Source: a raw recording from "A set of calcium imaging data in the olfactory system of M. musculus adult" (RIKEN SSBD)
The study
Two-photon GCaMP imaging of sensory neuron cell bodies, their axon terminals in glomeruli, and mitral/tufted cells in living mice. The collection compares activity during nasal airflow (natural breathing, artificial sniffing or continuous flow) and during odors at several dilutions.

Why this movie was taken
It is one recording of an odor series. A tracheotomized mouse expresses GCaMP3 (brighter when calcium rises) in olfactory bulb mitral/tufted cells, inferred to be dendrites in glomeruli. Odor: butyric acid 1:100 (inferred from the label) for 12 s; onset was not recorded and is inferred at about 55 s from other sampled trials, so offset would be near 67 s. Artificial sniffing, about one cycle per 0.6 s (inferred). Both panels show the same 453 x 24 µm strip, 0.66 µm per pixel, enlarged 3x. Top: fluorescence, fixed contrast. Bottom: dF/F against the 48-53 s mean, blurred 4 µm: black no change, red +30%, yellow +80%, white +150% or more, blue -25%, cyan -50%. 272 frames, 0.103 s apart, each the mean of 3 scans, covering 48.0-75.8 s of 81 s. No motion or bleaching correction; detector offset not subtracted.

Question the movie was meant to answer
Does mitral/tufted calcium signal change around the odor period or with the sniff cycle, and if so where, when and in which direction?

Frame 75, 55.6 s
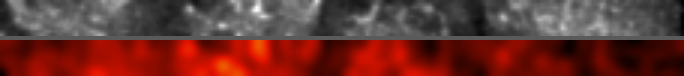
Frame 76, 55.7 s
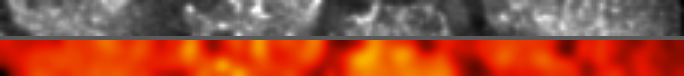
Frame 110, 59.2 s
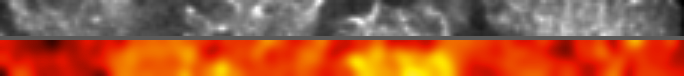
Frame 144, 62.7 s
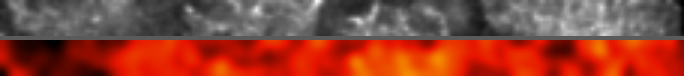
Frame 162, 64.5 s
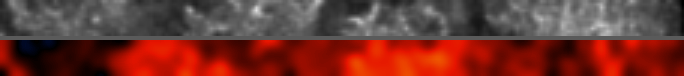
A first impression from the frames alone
The sniff-pulse delay between two glomerular regions appears only during odor. Summary measurements: the far dense patch crests within about 10 ms of the punctum patch before odor, about 75 ms later during odor, and nearly together again afterward. Repeats give 70-85 ms during odor. Established: mitral/tufted cells can differ in their phase within the sniff. Inference: odor-driven and mechanical input may reach a glomerulus with different latencies, so the summed pulse shifts when odor dominates. The delay is shorter than one 0.103 s frame and comes from fits over cycles. A change in pulse shape, such as slower decay on a high calcium level, could mimic a delay.

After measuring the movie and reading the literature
Odor pulls two glomeruli's sniff rhythms apart
In four recordings from one mouse, two smell-center relay stations brighten nearly together with each puff of plain air, but while butyric acid is present one peaks about 75 thousandths of a second after the other, and the gap closes again within a few seconds after the odor ends.

What could not be tested comes first: no axon-terminal, airflow-only or dilution movie was available, so the cause of the effect is open. All four movies are one field, one mouse, one odor.

A sniff moves air through the nose about every 0.6 s, and most glomeruli in this strip brighten with each cycle even without odor. One dominant spectral peak at 1.66-1.68 Hz appears before, during and after odor. Does odor change the order in which glomeruli brighten?

For the dense right patch (R) and the second patch from the left (M), it does. R trails M by more than 30 ms in 64 of 64 odor cycles, against 3 of 44 before and 11 of 44 after. Movie means are -9, +77 and +4 ms. Cross-correlation agrees, and halves of one patch differ by at most 16 ms. Against the left patch the effect is smaller (56 of 64 cycles) and recovers incompletely. The lag steps at patch borders.

The first reader worried that slower decay could mimic a delay. R also rises later at the first odor sniff, by 56-80 ms at the quarter-rise point. Simulated indicators given identical inputs shift by 11-38 ms at most, and the lag persists as R falls from about twice to about 1.2 times baseline. Kinetics may add some of the lag. Three-scan averaging, gamma and saturation do not produce it; motion is tiny.

Some measurements weaken the picture. R's rhythm is weak outside odor, and its pre-odor rise estimates scatter from -76 to +25 ms relative to M. Some short windows just before odor stray to -70 ms. Subtracting the dark gap raises the lag to 108-124 ms, so its exact size is uncertain.

The reader's idea, that odor input with a different latency adds to airflow input, fits early in odor: the added component is early in M and late in R. But it moves later during the odor in both patches, so fixed latencies are not enough. Inhibition in the bulb fits too.

The finding is real but ordinary for this dataset. The record has no paper. The likely source, Iwata et al. 2017, could not be opened; PMC12506969 summarises it as showing that odors shift the phase of airflow-driven mitral/tufted oscillations, dependent on mechanical stimulation. Odor- and glomerulus-specific latencies are also reported, as are odor-evoked phase advances. What may remain is the steady relative lag while the response adapts, from one field without an airflow record.

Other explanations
1. Slower indicator decay at high calcium (the reader's refuter). Tests: a single-pole indicator's lag rises only 20 ms for tau 0.3 to 1 s. With identical inputs, simulated level-dependent decay in R changes the lag 11-38 ms, and worst cases with M speeding up while R slows change it 23-31 ms, versus about 86 ms measured. R falls from 1.88-2.04 to 1.17-1.27 times baseline while the lag stays 63-93 ms. First-sniff rise is also later. May contribute 10-30 ms; about 5% as the main cause. Limit: simple models, one drive shape, no measured GCaMP3 kinetics.
2. Inhibition in the bulb delays R or advances M. Fits all measurements; decisive test not available. About 30%, can coexist.
3. Mitral versus tufted dendrites dominate different patches. Cannot be tested here. About 10%.
4. Raw-data processing. Known inputs put through 3-scan averaging return 0 and 75 ms correctly; lag is the same without gamma inversion (73-82 ms) and without saturated pixels (72-83 ms). No duplicate frames. Sniff-locked image shift at most 0.23 display px. The dF/F panel was not used. Under 2%.
5. Shared background: subtraction enlarges the lag rather than removing it.

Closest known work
Nearest opened: PMC12506969, which summarises Iwata et al. 2017 (not opened): odors shift the phase of airflow-driven mitral/tufted oscillations. Same effect, probably the same data. Left as new: at most the milliseconds for this pair, and the steady relative lag while the response adapts; neither was checked against the paper.
PMC13116878 (opened): cites Iwata for airflow-driven glomerular responses; no phase shift in the passages read.
PMC8059884 (opened): glomeruli activated by one odorant differ in inhalation-linked onset latency, in the range of sensory-input latencies. Differs: glutamate reporter, slow inhalation, no odor-free rhythm compared in the passages read.
PMC12236928 (opened): two glomeruli swap latency rank between odors. Differs: awake, onset latency.
PMC7378796 (opened): odor advances putative mitral cell spikes in the sniff (269 to 207 ms). Differs: patch recording, advance only.
PMC6597857 (opened): diverse mitral and tufted latencies under artificial inhalation of odor. Differs: 0.25 Hz inhalations.
PMC3610170 (opened, no keyword match).

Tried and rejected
Level-dependent indicator decay: too small. Motion, saturation, gamma, 3-scan averaging: rejected. Fit artefact: cross-correlation, split halves and single-cycle fits agree. Wrong patch: L gives the same direction, smaller. Second-harmonic rise and crest outside odor: too noisy to use alone. A check failed on a missing library. The source paper was not found in ten searches.

